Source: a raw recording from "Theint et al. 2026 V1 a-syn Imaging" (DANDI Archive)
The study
The authors inject primary visual cortex (V1) of Thy1-jRGECO1a mice with alpha-synuclein pre-formed fibrils, which seed aggregates, or a control solution, and image the awake mice through a cranial window over the following months, to ask how this pathology affects spontaneous and visually evoked activity.

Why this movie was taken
It is one of many recordings, not chosen for what it shows, and may be uneventful. Male mouse 123, awake and head-fixed before a black screen, 7 months after injection; the file does not say which injection. Two-photon imaging, one plane 111 µm deep in upper V1. Left: jRGECO1a fluorescence, brighter when neurons and their processes fire; it does not report aggregates. Right: same field, dF/F against each pixel's 30th percentile in this clip, 0% black to +60% white; faint flickering grain is photon noise. The clip covers 0 to 59.6 s: 150 frames, 0.4 s apart, each averaging four raw frames taken at 10 Hz, so fast events are blurred. Pixels 1.1 µm. Frames were smoothed and rigidly aligned; depth motion and bleaching are uncorrected. It is an excerpt (600 of 3000 raw frames).

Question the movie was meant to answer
Without a visual stimulus, which cells or processes change brightness, when, how often and how strongly, and do any change together?

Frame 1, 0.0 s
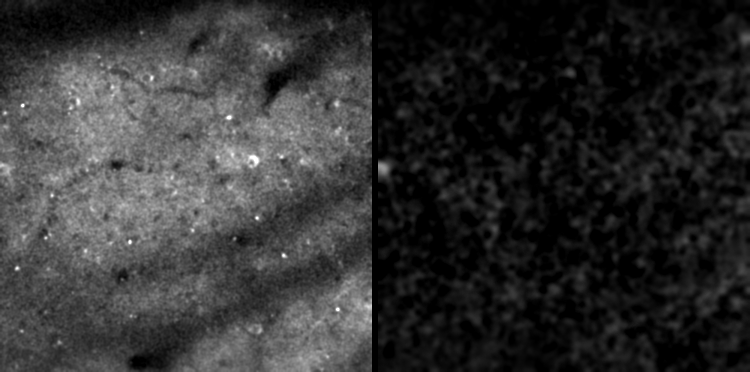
The tissue is upper V1 of an awake mouse, near the layer 1 to layer 2 border, where dendrites and axons form a dense neuropil around sparse cell bodies. In Thy1-jRGECO1a mice layer 5 cells usually express more indicator than layer 2/3 cells (PMC6181368), so part of this neuropil is probably apical tufts of deeper neurons. When a neuron fires, calcium enters through voltage-gated channels and binds jRGECO1a, which brightens, then fades as calcium is cleared; in these mice the mean half-decay was only 110 to 180 ms (PMC6181368), so a burst that ends can be largely gone one averaged frame later. Even before a black screen, V1 keeps firing through recurrent, thalamic and arousal-related input. Neither the treatment nor any aggregates can be read from this image.

At this moment the network is mostly quiet, with only weak grain in dF/F over the neuropil. The exception is a soma-sized spot at the left edge, over a bright structure in the raw image and about 30% above baseline, probably a neuron cut by the field border and already active. A bright ring-shaped cell body right of the field centre, its nucleus excluding indicator, shows no matching dF/F rise, so its brightness is not a current transient. The many compact puncta are similarly steady, perhaps indicator held in lysosomes, as known for jRGECO1a (PMC4846379). Thin dark lines are probably capillaries, and the broad dark bands shadows of surface vessels.

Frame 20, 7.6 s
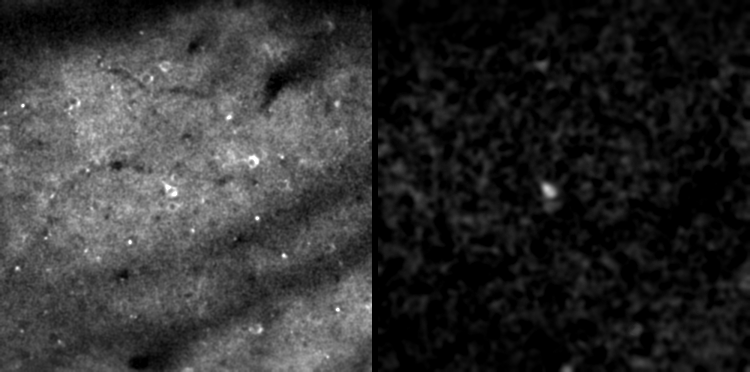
Spontaneous firing passes among a few scattered neurons rather than recruiting the whole local network. The neuron at the field edge stays active until 1.2 s and is back to baseline by 1.6 s, confirming a calcium transient. A soma beside the upper capillary is dim at first, then rises at 0.4 s, reaches the top of the scale by 0.8 s and stays strongly elevated until 3.2 s. Nearly three seconds far outlast the decay of a single transient, so the cell is probably spiking repeatedly. A weaker mid-left soma brightens with it at 0.4 to 0.8 s only.

From 3.2 to 4.4 s several weaker soma-sized spots rise together in the lower field, including a ring-shaped soma, suggesting loosely shared input; one such coincidence does not establish coupling. Most have faded by 5.2 s. At 6.4 s dF/F falls across the whole field while puncta and capillaries keep their contrast, so a lull in neuropil input is more likely than a shift in depth.

From 7.2 s a triangular soma mid-field fires, with a fainter rise in the ring-shaped cell just below it, while the upper neuron weakly reactivates. The steady central ring cell still shows no transient.

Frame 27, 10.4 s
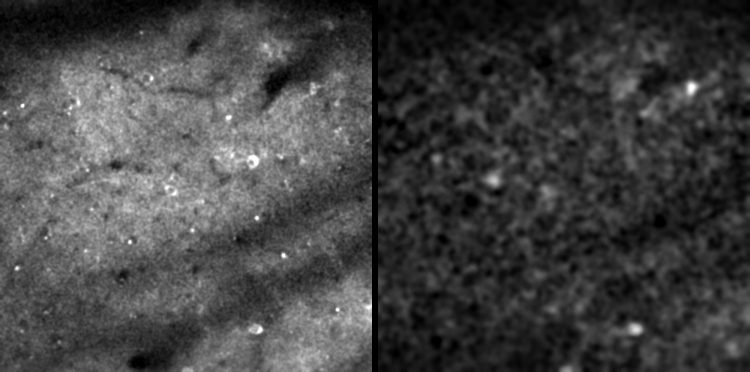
Two mid- and upper-field neurons finish overlapping calcium transients, and a different set of cells then becomes active as the neuropil brightens. The triangular soma peaks at 8.0 s, when a thin process leading from it also brightens, probably its proximal dendrite filling with calcium as spikes back-propagate. The upper capillary neuron peaks at the same moment but fades more slowly, still about 20% above baseline at 8.8 s when the triangular cell is almost quiet, so it probably kept firing longer. Their overlap is one coincidence, not proof of coupling.

After a brief dip, the lower ring-shaped soma that joined the 4.0 s group reactivates, clear at 9.6 s and stronger now, near 45%, with hardly any of its former partners. At 10.4 s other somata rise beside the large vessel shadow and left of the triangular cell, along with neuropil across the whole field. Puncta keep their contrast during this rise, so refocusing is an unlikely cause; input shared across the field, recurrent or arousal-related, is the more plausible one.

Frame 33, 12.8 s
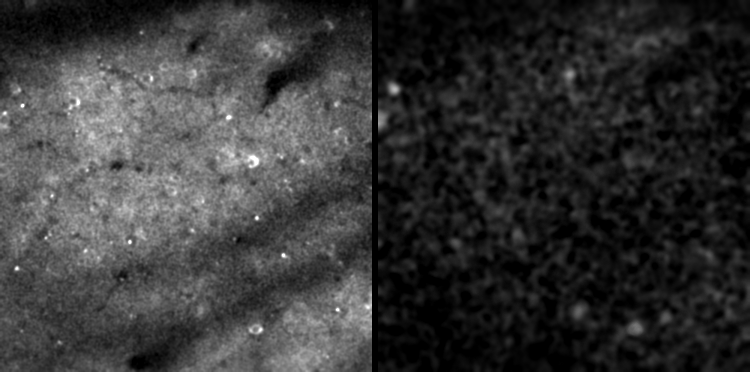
The neuropil reaches its strongest activity so far, and individual neurons fire in sequence on top of it. Fluorescence over the whole field runs about 10% above its average from 10.4 to 12.4 s. In other mouse V1 recordings such stimulus-independent neuropil changes are coherent over at least 200 µm (PMC5519560), which suggests widely shared input here too, perhaps arousal-related.

The cell beside the large vessel shadow, first seen at 10.4 s, declines over about two seconds, too slowly for indicator decay alone, so its firing probably tapers off. Its neighbour across that shadow starts at 10.8 s, peaks near the top of the scale at 11.2 s and has halved by 12.0 s, when an upper-left ring-shaped soma flares for a frame and falls by nearly half. The lower ring-shaped soma climbs to a plateau of about 45% until 11.6 s, then drops towards 25%; a weaker cell nearby is clear from 11.2 s and declines alongside it, so the two may share input.

At 12.8 s the neuropil signal drops back towards its usual level. One left-side soma has been active since 12.0 s and persists, favouring a real transient; a second spot at the border is new.

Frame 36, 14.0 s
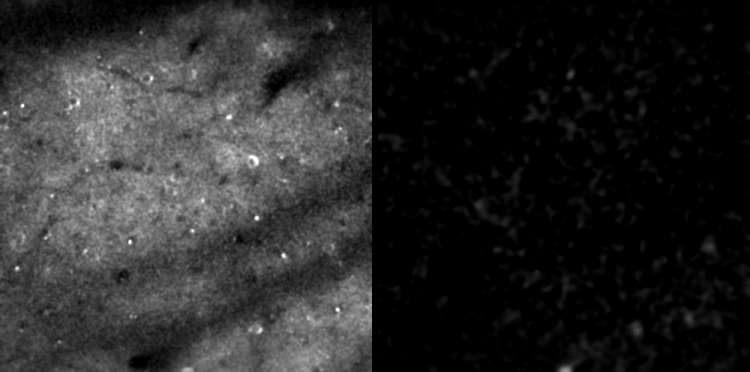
Local activity sinks into another lull, nearly as deep as the one at 6.4 s, with almost no neuron firing strongly. Neuropil dF/F falls steadily through 13.2 and 13.6 s, and most of the field now lies at or below baseline. That gradual fall fits waning input to dendrites and axons, perhaps as arousal changes; puncta and capillaries keep nearly the same contrast, so depth drift need not explain it. The left-side soma fades stepwise over these frames, as a neuron does when its firing tapers off.

The lower ring-shaped soma keeps declining and is almost at baseline, as is its weaker neighbour, so the two end within a frame or so of each other. At 13.6 s a cell between the vessel shadows at right and a mid-field soma rise weakly, then fade. At or beside the central ring cell there is also a faint rise at 13.2 to 13.6 s, too small to call firing. A soma-sized spot appears at the lower border in both views at 14.0 s, possibly a new transient.

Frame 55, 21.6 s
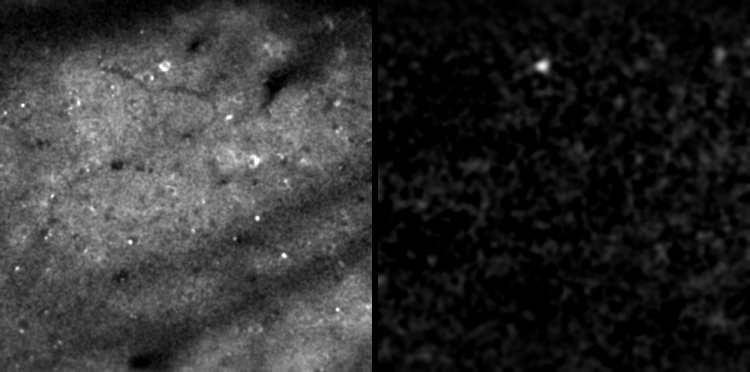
Neuropil input collapses to its lowest level so far and recovers, while firing stays sparse and one upper neuron fires three times. The lower-border cell peaks at 14.4 s, near 50%, and fades through 15.2 s, confirming a transient. At 16.0 s dF/F is blank everywhere, with fluorescence 13% below average; puncta stand out at least as well as usual, so neither dimmer illumination nor defocus is a good explanation, and a real lull in input is likely. Recovery starts at the upper left at 16.4 to 16.8 s, where a few small spots are first to reappear.

The soma just above the upper capillary flares at 18.4 s, is quiet by 18.8 s, flares again to about 50% at 19.6 s, falls by half, then reaches the top of the scale from 20.8 to 21.2 s and is still strong now. This looks like repeated bursts rather than one steady climb. Two of them come while the neuropil is near blank, so this cell can fire strongly without raised local input.

An upper-left ring-shaped soma and the lower ring-shaped soma are active at 17.6 to 18.0 s; at 19.2 s the signal lies instead in a cell adjoining the latter, alongside weaker spots at the lower left and by the oblique vessel shadow. Shared input among these is only a guess.

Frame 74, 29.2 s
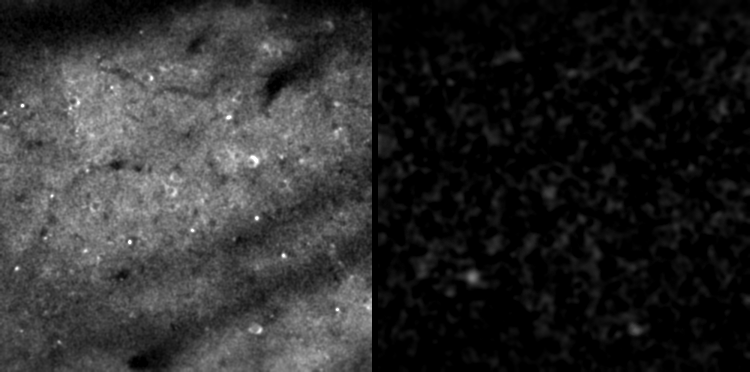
Firing stays sparse and moves between scattered neurons, with no sustained group activity. The upper neuron's burst is almost gone by 22.0 s, but the same cell fires again from 27.2 to 28.0 s, reaching the top of the scale at 27.6 s, one of the few cells here that clearly repeats. A lower-left soma is bright in both views at 22.8 s and at baseline by 24.0 s, and a ring-shaped cell left of the large vessel shadow flashes at 24.8 s. The neuron cut by the left border, active at the start, rises at 26.0 s, reaches the top of the scale at 26.4 s and is gone by 27.6 s, which fits a spike burst of about a second. An upper-left ring-shaped soma flashes at 28.4 s. Now a small lower-left spot rises, while the lower ring-shaped soma has been faintly elevated since 28.0 s.

Neuropil dF/F drops at 22.8 and 25.6 s, rises diffusely from 26.0 to 28.4 s, then falls again. Shared input or arousal could do this. Puncta keep their contrast through these drops, so depth motion is unlikely to be the main cause.

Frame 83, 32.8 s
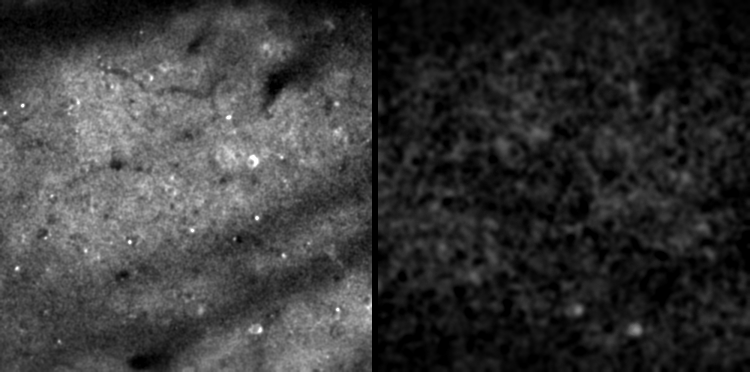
The mid-field pair of neighbouring neurons becomes active again, while the rest of the network keeps firing sparsely. Both somata rise to about 30% at 29.6 s. The upper, triangular one then reaches about 50% at 30.0 to 30.4 s while its partner falls back. This is the second time the pair rises together, as at 7.6 s, so shared input is possible; because the partner dims while the triangular cell is brightest, signal spreading from one to the other is a poor explanation. A soma near the left edge, lower than the one cut by the border, flares just as strongly at 30.4 s for a single frame. Both strong signals have fallen by 30.8 s, a rate that jRGECO1a allows once a short burst stops. The triangular cell fires again, more weakly, at 32.0 to 32.4 s without the left-side cell.

The lower ring-shaped soma stays modestly elevated throughout, between about 15 and 30%, so it is probably firing persistently, and the weaker cell that accompanied it near 11.6 s joins again at 32.8 s. Neuropil rises diffusely at 29.6 and again by 32.4 to 32.8 s.

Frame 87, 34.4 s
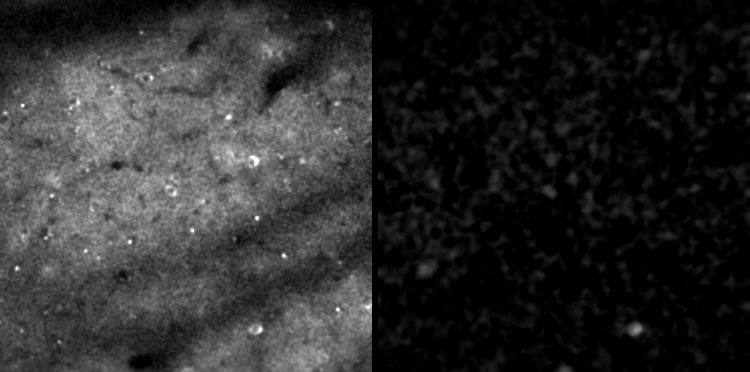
One neuron beside the large vessel shadow fires briefly while the lower ring-shaped soma stays active, so firing remains sparse and individual cells differ in how long it lasts. The vessel-side soma first rises at 33.6 s, is strong at 34.0 s and is nearly at baseline at 34.4 s. A fall within one frame fits the end of a short spike burst, since the mean half-decay in these mice was under 0.2 s (PMC6181368). A fainter upper-field spot at 34.0 s vanishes with it; that single coincidence is weak evidence of shared input.

The lower ring-shaped soma keeps a similar signal throughout, about 30 to 40%, even as the neuropil drops, which supports repeated firing. Its weaker companion fades by 33.6 s, so this time the two end separately.

At 34.4 s the neuropil falls while puncta and capillaries keep their contrast, so input has probably waned. Mid-field and lower-left rises in that frame are too faint to call firing. A spot at the lower border, in the place of the cell active at 14.4 s, is present from 34.0 s.

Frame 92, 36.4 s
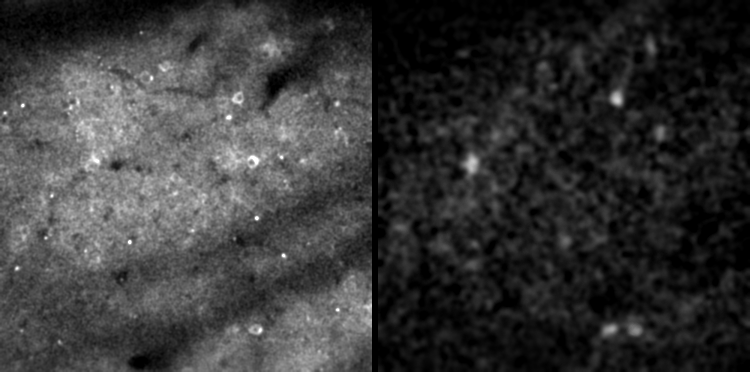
After about a second of near silence, several scattered neurons become active almost together. The lower ring-shaped soma first fades, halving between 34.4 and 34.8 s and almost at baseline by 35.6 s, as expected when its long firing stops. Neuropil is also at its lowest for this interval then.

At 36.0 s the upper capillary neuron, a soma at mid-left, one below the large vessel shadow and a mid-field spot rise together, with a weaker rise in the lower ring-shaped soma and in the cell directly adjoining it. That adjoining cell is the one seen at 19.2 s, not the more distant companion of the earlier long elevations. By 36.4 s the mid-left soma and the lower two are stronger, a ring-shaped cell left of the vessel shadow has switched on at over 40%, and the others are fading. Neuropil rises too, so a shared recurrent or arousal-related input is plausible. The upper capillary and mid-left neurons rose together before, at 0.4 to 0.8 s and at 20.8 s, which strengthens the case for input common to them.

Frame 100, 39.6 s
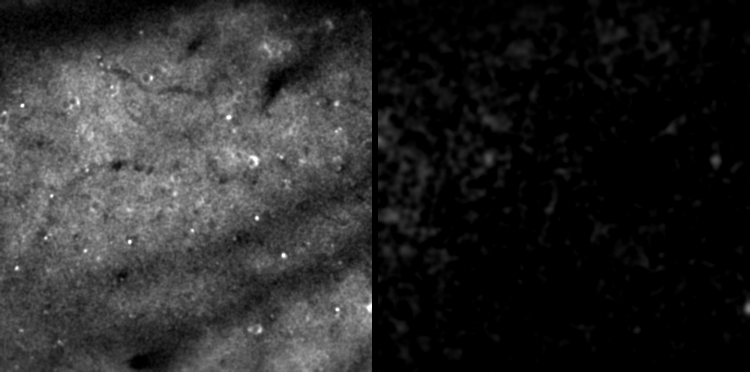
Activity passes on to different neurons, so the co-activation at 36.4 s does not become a sustained network event. At 36.8 s the vessel-side cell is fading, and a broader patch beside the mid-left soma brightens, perhaps its processes or local neuropil. At 37.2 s a ring-shaped soma farther down the mid-left field fires strongly, to about 50%, with short streaks beside it, and is mostly gone one frame later. The lower ring-shaped soma is still elevated until 37.2 s, whereas the cell adjoining it has already faded.

At 37.6 s the triangular neuron fires strongly and its thin process brightens again, as at 8.0 s, supporting back-propagating spikes in a proximal dendrite. Its partner below shows no clear rise, which weakens the case for strong shared input between them. A soma near the left edge is active at the same time. The triangular soma is faint by 38.0 s though its outline remains visible, so its calcium has fallen while the cell stays in focus.

A soma at the lower right edge rises from 38.8 s and peaks near 50% at 39.2 s, when a smaller right-hand cell joins it and the neuropil rises diffusely. Both cells are fading but still visible during the field-wide drop at 39.6 s, favouring real transients.

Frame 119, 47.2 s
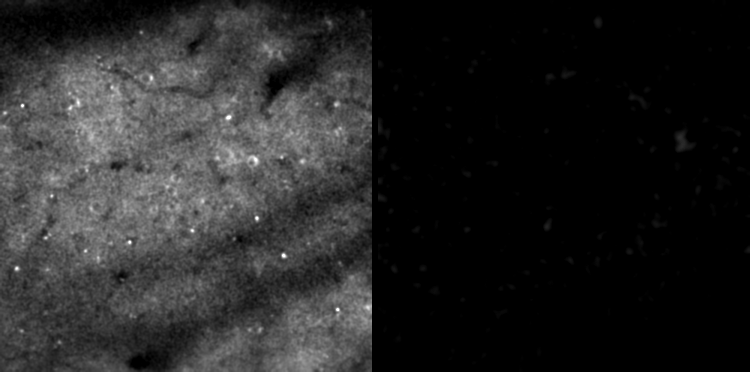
Activity drops to a near-blank lull at 40.0 s, about 9% below average fluorescence and the deepest since 16.0 s, then returns as small sets of neurons and finally falls almost silent again. At 40.8 s the upper capillary neuron and a mid-left soma are active together, as at 36.0 s; a repeated pairing makes shared input more plausible, though the upper neuron often fires without the other. The cell adjoining the lower ring-shaped soma rises weakly too.

Those signals have faded by 42.0 s, and two somata below the large vessel shadow, one on either side, are strongly active. They are not the pair that fired in sequence near 11 s; the left-hand one is the ring-shaped cell of 36.4 s. It rises from 41.2 s, peaks at 42.0 s and is quiet by 42.4 s, while its neighbour stays bright until 42.4 s, with thin processes beside it that are probably dendrites carrying calcium. The left-hand cell fires again at 43.2 to 43.6 s, when the upper capillary neuron flares to about 50% and then declines, still weakly raised at 45.2 s.

Neuropil is modestly raised at 42.0 and 44.4 to 45.2 s, yet at 44.8 s only a lower-left spot stands out, so raised neuropil need not accompany strong somatic firing. A soma right of the central ring cell rises at 45.2 to 45.6 s, and a different soma by the upper capillary modestly at 45.6 to 46.0 s. dF/F then sinks to near blank at 47.2 s while puncta keep their contrast, which favours waning input over defocus.

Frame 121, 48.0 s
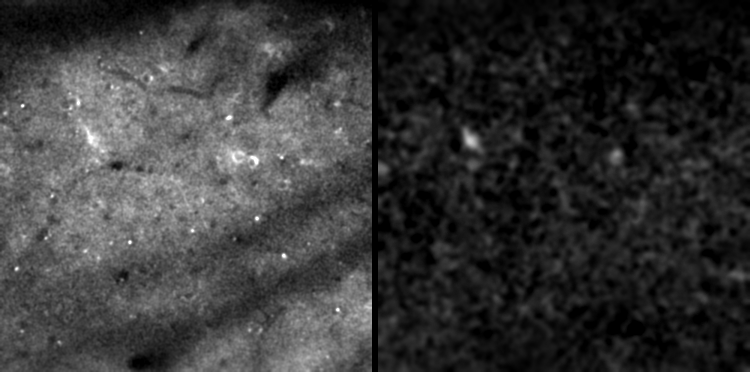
Neuropil signal recovers from the near-blank lull, and two separate structures then brighten together, so activity resumes locally rather than across the network. Neuropil dF/F returns in patches at 47.6 s and more evenly by 48.0 s, when it is slightly above its usual level. With no soma yet strongly active at 47.6 s, the recovery need not reflect local firing.

At 48.0 s an elongated mid-left structure is the strongest signal, at about 40%. It lies some 20 µm from the mid-left soma active at 36.0 and 40.8 s, which is itself only weakly raised, and it tapers towards that soma, so it could be one of its dendrites or a different cell. A ring-shaped soma beside the steady central ring cell rises more weakly, while the central cell again shows no comparable transient.

The two rises share one frame, which fits shared input but is weak evidence. Fixed structures match their usual pattern slightly less well in this frame, so a small focus shift may add to both signals.

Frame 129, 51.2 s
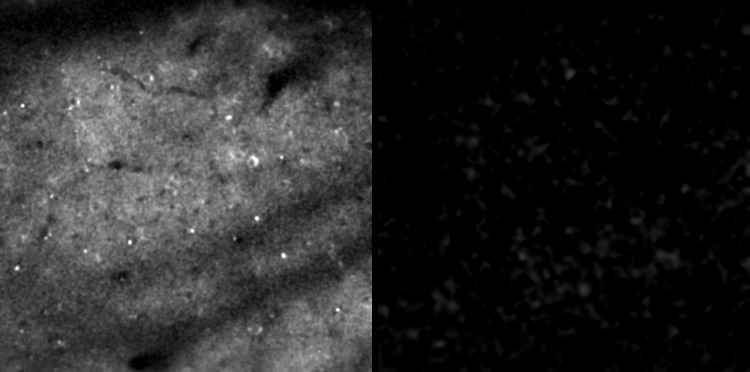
Firing thins to isolated cells, and then the neuropil sinks into another near-silent lull. The elongated mid-left structure and the ring beside the central cell have both fallen almost to baseline by 48.4 s. Because jRGECO1a can lose most of a transient within one frame in these mice, that loss is compatible with short calcium events, though a focus shift is not excluded.

The upper capillary neuron rises modestly at 48.4 s, to about 25%. A lower-left spot brightens gradually from 48.8 s and is clearest at 49.6 s with a short streak beside it, perhaps a cell and its process; it fades from 50.0 s and is gone by 50.8 s. A second cell nearer the lower-left corner, in the place of the one active at 22.8 s, gives the strongest transient here: it appears at 50.0 s, peaks above 40% at 50.4 s and is nearly gone by 50.8 s.

Neuropil dF/F stays diffusely raised until 50.4 s, then falls to nearly blank at 51.2 s. Capillaries and puncta keep their contrast, so waning input is the more plausible cause.

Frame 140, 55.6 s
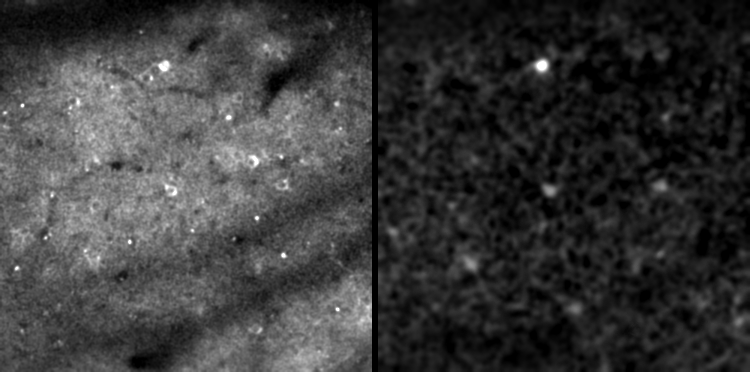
Neuropil input recovers from the lull by 52.0 s, and firing again passes between isolated neurons before the upper capillary neuron gives one of the strongest transients of the clip. That neuron rises modestly at 52.0 s, is quiet by 52.8 s, is near the top of the scale at 55.2 s and stays there now, probably a fresh spike burst. In between, a soma near the right edge flares at 52.8 to 53.2 s and is gone by 53.6 s, a lower-left cell rises at 54.0 s, and the neuropil dips sharply for one frame at 54.4 s.

The mid-left soma and upper neuron rise together faintly at 52.0 s. Later the mid-left soma peaks at 54.8 s and is fading as the upper neuron surges one frame later. As at 36.0 and 40.8 s, its rise falls close to one in the upper neuron, which fits a loosely timed shared input.

At 55.2 s a soma right of the central ring cell, an upper-field spot and the cell adjoining the lower ring-shaped soma also rise, each to about 25 to 35%. By 55.6 s these are fading, while the triangular soma and two lower-field spots rise weakly, so a brief, scattered group has been active over two frames as the neuropil rises.

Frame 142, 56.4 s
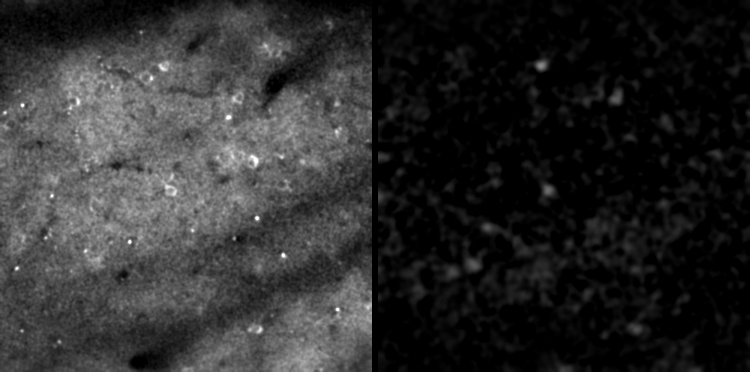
The upper capillary neuron's burst ends and its calcium clears, while a few other cells and a process brighten weakly. Its signal, at the top of the scale at 55.6 s, is still strong at 56.0 s and halves to a moderate level now, with its outline visible throughout. The cell therefore probably kept firing until about 56.0 s, and the final fall fits indicator decay.

A lower-left soma, already faint at 55.6 s, strengthens at 56.0 s and then weakens. A mid-left spot with a thin streak leading from it appears at 56.0 s and persists, perhaps a small dendrite and its branch carrying calcium. The ring-shaped cell left of the large vessel shadow, which fired at 24.8, 36.4 and 42.0 s, rises to about 30% at 56.0 s and is fading now; its outline appears with its calcium, as expected of a cell that is dim at rest.

The triangular soma brightens, nearly vanishes and returns across three frames, which could be two brief weak events or a small focus change; the signal is too small to decide. Neuropil dF/F falls, most in the upper field.

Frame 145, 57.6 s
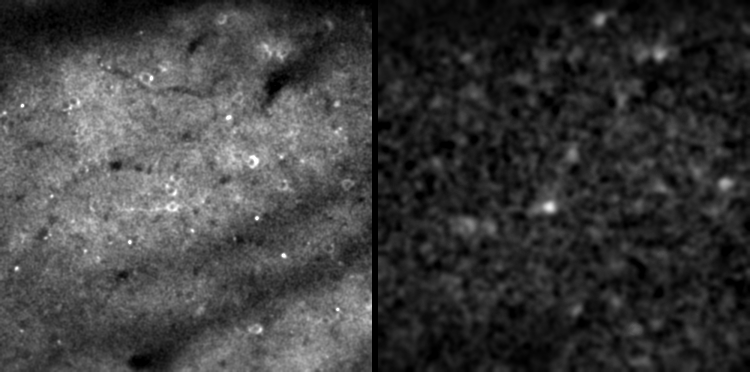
Neuropil activity passes through a shallow lull and recovers, and several scattered neurons then brighten together, with one mid-field cell dominating. At 56.8 s dF/F is low across the field and the upper capillary neuron is near baseline, completing a decay that the indicator's kinetics explain once firing stops. The mid-left spot and streak are gone too. Neuropil returns at 57.2 s, when a soma right of the central ring cell rises weakly; it is still raised in the next frame.

At 57.6 s the lower cell of the mid-field pair is strongest, at about 50%, with a faint tail to one side, possibly a process carrying calcium, while its triangular partner stays near baseline. The two neighbours can therefore fire separately. Weaker somata rise at the top border, beside the large vessel shadow and at the right edge. Shared recurrent or arousal-related input could recruit them during the neuropil rise. New ring outlines appear in the raw image at several of these sites, as firing would produce in cells that are dim at rest; a focus change could do the same, and their decay will be the better test.

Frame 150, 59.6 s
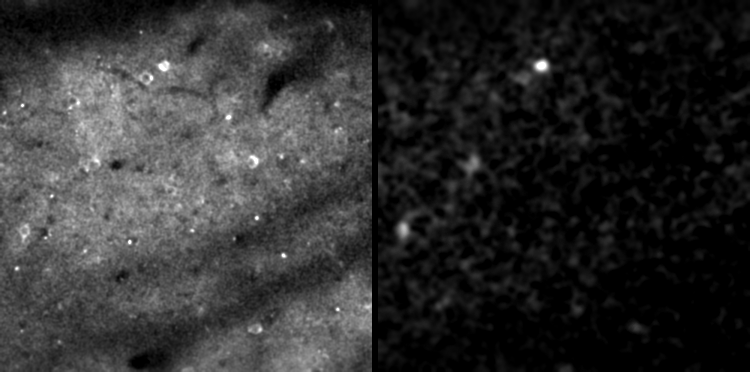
The upper capillary neuron fires a sustained burst near the display ceiling, while other cells take brief turns. Its calcium jumps to nearly 50% at 58.0 s, reaches the top of the scale by 58.8 s and stays there to the end, even as neuropil dF/F falls. Such a plateau outlasts a single jRGECO1a transient, so the cell is probably spiking repeatedly; the clip ends before the burst does. It is already two seconds long, though the episode of 0.4 to 3.2 s lasted longer. The adjacent ring-shaped soma rises clearly only at 58.0 s.

The group seen at 57.6 s breaks up. The dominant mid-field soma drops to about 20% by 58.0 s, a fall that indicator decay allows after a short burst, whereas the top-border and right-edge cells stay as bright or brighter until 58.0 s. The soma right of the central ring cell climbs to over 50% at 58.4 s and fades over the next two frames, a lower-left soma spans 58.4 to 58.8 s, and the mid-left soma is active from 58.8 to 59.6 s, again overlapping the upper neuron. The staggered times argue against tight synchrony of the whole group.

At 59.6 s neuropil falls most at right and below, while the left-side soma that flared at 30.4 s rises again in the same place, probably a real transient.

